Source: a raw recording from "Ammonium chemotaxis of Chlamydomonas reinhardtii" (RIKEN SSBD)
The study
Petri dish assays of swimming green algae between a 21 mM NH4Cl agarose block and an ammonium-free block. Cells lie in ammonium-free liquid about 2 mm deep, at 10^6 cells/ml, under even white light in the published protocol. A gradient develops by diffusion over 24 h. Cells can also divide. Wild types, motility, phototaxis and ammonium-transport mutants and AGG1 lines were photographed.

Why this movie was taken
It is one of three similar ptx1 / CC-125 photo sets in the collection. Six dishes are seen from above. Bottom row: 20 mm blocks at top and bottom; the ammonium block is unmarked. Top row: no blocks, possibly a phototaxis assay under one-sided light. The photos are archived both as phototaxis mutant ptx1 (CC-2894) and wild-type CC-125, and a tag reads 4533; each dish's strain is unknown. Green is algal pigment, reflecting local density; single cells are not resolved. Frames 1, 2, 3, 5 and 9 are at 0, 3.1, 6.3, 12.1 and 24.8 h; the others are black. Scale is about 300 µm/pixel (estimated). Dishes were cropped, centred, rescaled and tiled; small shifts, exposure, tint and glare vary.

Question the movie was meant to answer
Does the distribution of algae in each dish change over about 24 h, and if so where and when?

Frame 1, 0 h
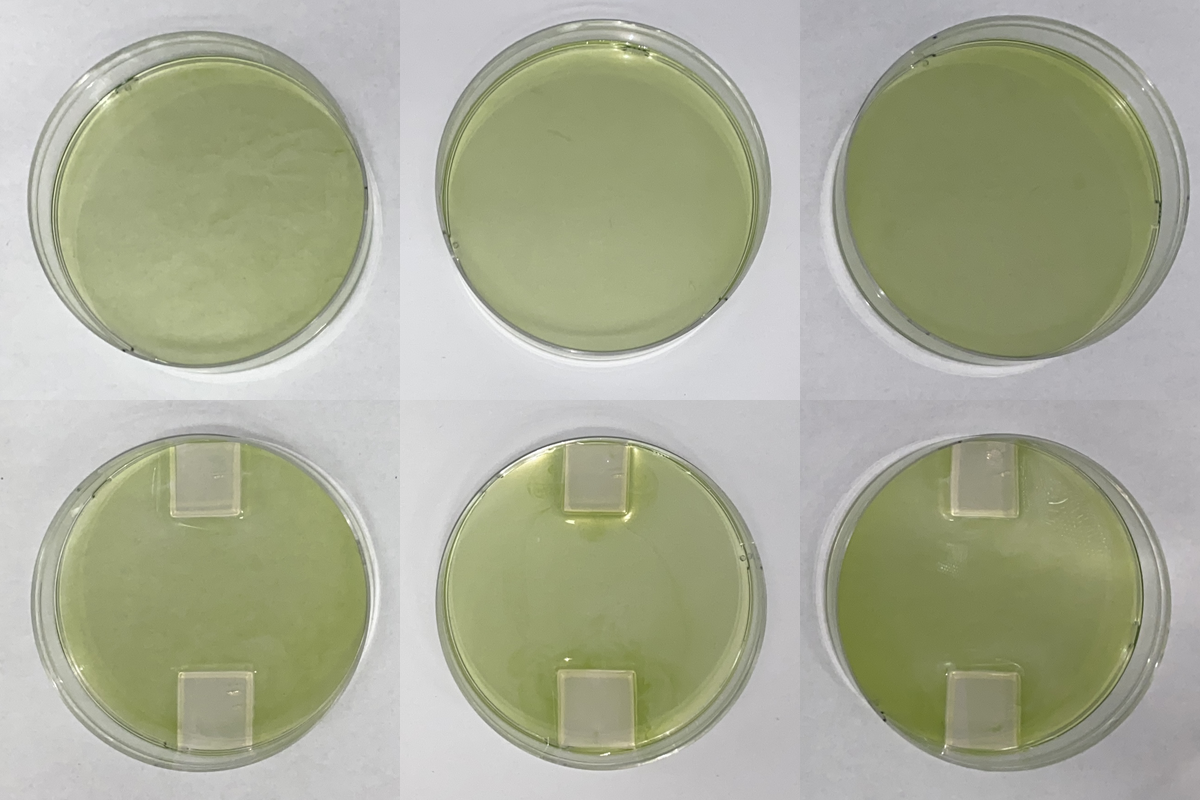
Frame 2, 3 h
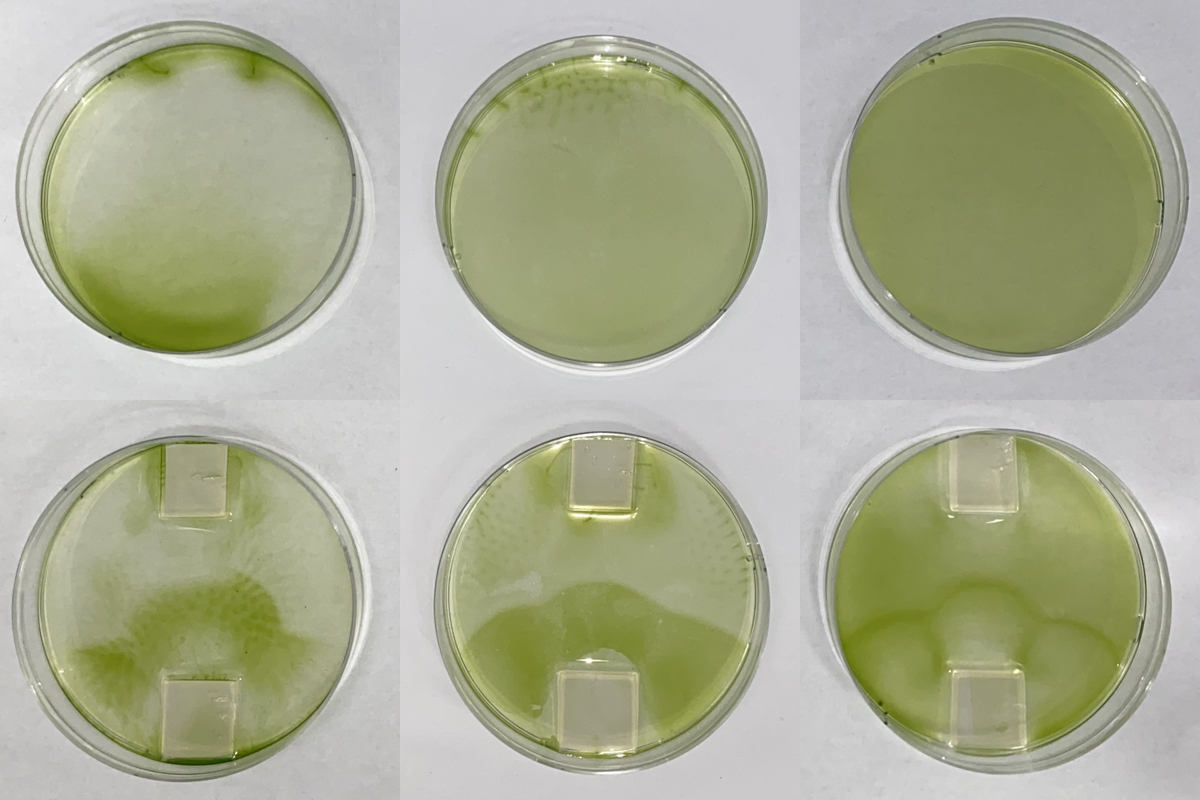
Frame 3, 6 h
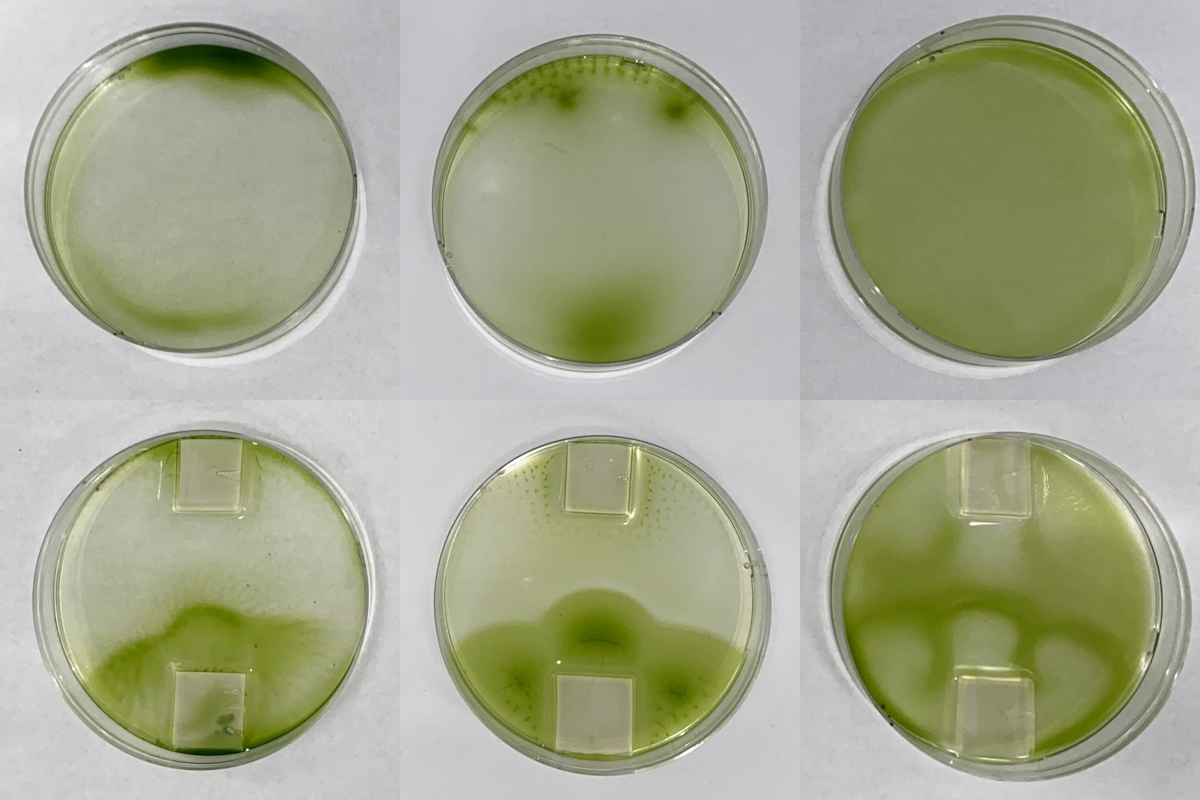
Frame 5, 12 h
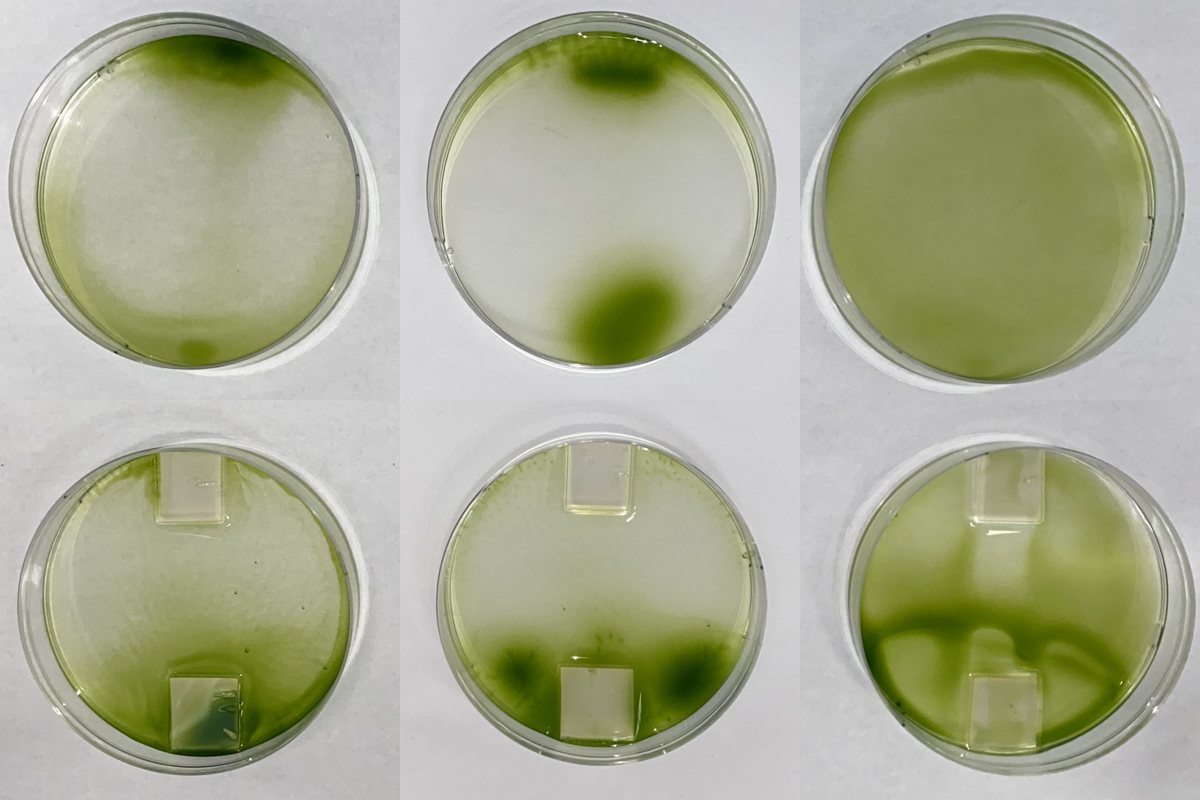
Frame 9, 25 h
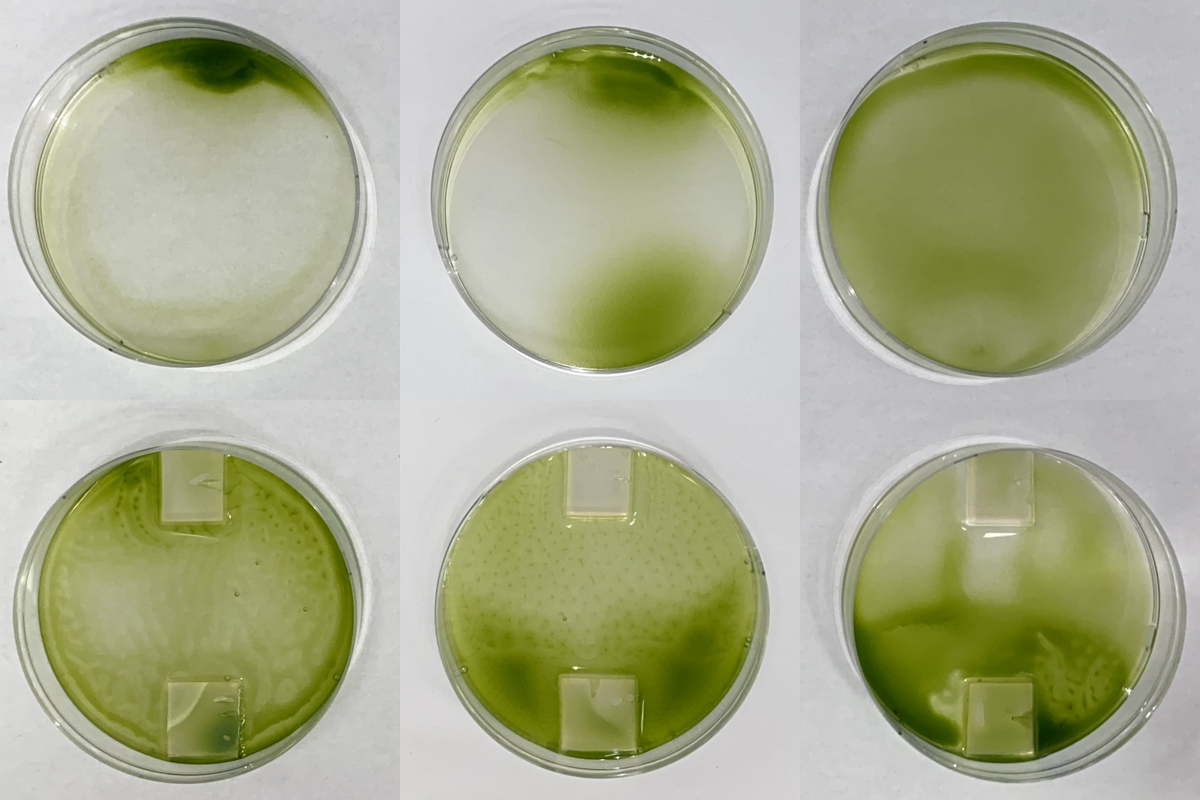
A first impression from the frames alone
The same three-lobed boundary appears in every dish, with cells filling opposite sides of it. Frames: by 3 h a scalloped boundary with one lobe per exposed gel face lies about 26-28 mm out in every block dish. In the left and middle dishes cells fill the inside. In the right dish the lobes are paler than a dense border line. Known: small-molecule diffusion alone should spread only millimetres in 3 h, and liquid leaving a salt gel is slightly denser than the medium. Inference: a thin gravity current along the floor probably carries ammonium far ahead of diffusion and sets the geometry, while strain-specific behaviour decides whether cells enter, stop at the edge or are displaced. Apparent chemotactic range in this assay could then partly measure outflow.

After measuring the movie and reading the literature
Three-lobed algal fronts that diffusion models do not reproduce
In a dish test of algae attracted to ammonium, cells line up along a scalloped edge one to two and a half centimetres from a gel block, and because none of the no-flow models tried gives that scalloped shape, slow liquid flow may help set where they gather, though no flow was measured.

What decides between flow and behaviour is missing: no dye, tracer, density-matched or paralysed-cell dish could be examined. What follows is a pattern that is seen and a cause that is inferred.

Seen: around the lower block, swimming algae form a scalloped edge, one lobe per exposed gel face, in 6 of 6 middle and right dishes across three experiments (three lobes in 5 of 6 at about 3 h and 6 of 6 at 6 h). The left dishes do not show it clearly (0 of 3). The edge stands 10-24 mm from the front face at 3 h and advances in 0 of 6 by 6 h; three stay, three retreat. The reader's 26-28 mm is the top of one experiment on the nominal scale. 'Opposite sides' holds in only 1 of 3 right dishes; the repeatable contrast is a dark rim against a filled zone. Recurrence rules out glare or tiling as the cause, but a top view sums depth and hides layers. Which block holds ammonium is unmarked; the lower is assumed from the paper's Figs 1, 2 and 5.

Does this need flow? Not for distance: diffusion from 21 mM reaches 17 mm at 0.1 mM and 21-22 mm at 0.01 mM by 3.1 h. Not for the halted edge either: a no-flow model in which cells take up ammonium stalls or reverses its edge at assumed uptake rates of 0.3-1 mM/h. That removed one of my own arguments. Shape is what remains. Real edges are notched by 2-9 mm near block corners in the traces I trust; diffusion, averaged salt-density spreading, and diffusion with uptake and chemotaxis stay at or below 1.1 mm. But the salt model makes no lobes either, so the reader's specific salt current is not supported. Small plumes stand off both blocks at setup in 1 of 9 dishes, and pale lobes at the upper block in 1 of 9, pointing to cold gel, handling or cell-driven circulation at least as much as to salt.

The nearest paper, PMC10319813, opened, explains the 3 h mid-dish band by collective migration. Its cell-free dye spread with an apparent coefficient 32 times the published value, attributed to image processing with flow set to zero. Real flow is an alternative reading, but the authors' explanation may be right. The text read does not discuss lobes; its figures could not be viewed. What is new is therefore narrow: the lobed shape, its repeat in two of three dish columns, and the failure of three simple models to make it. Swimming remains necessary for accumulation, since paralysed pf14 does not accumulate.

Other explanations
1. No-flow chemotaxis with uptake, about 0.25. For: gives distances of 4-15 mm or more and an edge that stalls or retreats; cells later crowd the lower block. Against: modelled edges are smooth. The model omits cell-cell attraction, patchy starts and depth, so it is not excluded.
2. Cell-driven circulation (bioconvection), about 0.3 as main cause, overlapping with flow above. For: dot lattices and plumes near blocks. Against: lobe number matches exposed faces, but that could be set by where cells gather.
3. Setup disturbance or slumping of cold gel (blocks kept at 4 C) as the seed, about 0.3, overlapping. For: plumes at both blocks at 0 h. Against: clear in 1 of 9 dishes; at 3 h the big lobes are at the lower block only.
4. Collective migration, the authors' reading: may concentrate cells but does not by itself predict one lobe per face (inference).
5. Image artefact, <0.05: the edge recurs in three experiments. Cropping, rescaling and glare affect distances by several px, and five photos hide all motion between them. A top view sums depth, so overlapping floor and surface layers could look like one edge.
6. Diffusiophoresis, <0.05 (inference). Uneven light could tilt the pattern left-right but does not explain ties to block faces.

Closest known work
PMC10319813 (opened; nearest): same assay, probably the same photos. Same: mid-dish band at 3 h, fast apparent dye and ammonium spread. Differs: band explained by collective migration, dye by image analysis, zero flow assumed; no lobes in the text. Left as new: one lobe per gel face, its repeat in 6 of 6 middle and right dishes, the non-advancing edge, and flow as an untested alternative.
PMC11621555 (opened, passages only): later lane assay called flow-free; dye D 7.5e-5 cm2/s, said to agree with published values but about 17 times the 4.4e-6 quoted in PMC10319813. No square block, no lobes.
PMC11924236, PMC12806025, PMC9573581 (search abstracts only, not opened): solute-driven flow in chambers; bacterial bioconvection plumes; hidden convection inflating measured diffusion. General principles only.
Searches for density-driven flow in chemotaxis dishes found no direct report.

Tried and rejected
Rejected: the claim that diffusion gives only millimetres. Withdrawn: my own argument that a static edge implies flow; uptake without flow also stalls or reverses the edge. Rejected as lobe maker: depth-averaged salt-density dispersion, which assumes well-mixed depth and no inertia and so does not test the first minutes. Replaced: automatic block tops and widths, which partly failed (main middle frame 2 was wrong by about 13 px), by grid readings. Not used: failed contour traces, mainly left dishes and the 10_29 right dish. Maps at 0 h were dominated by lighting. Could not open a paralysed-strain movie.

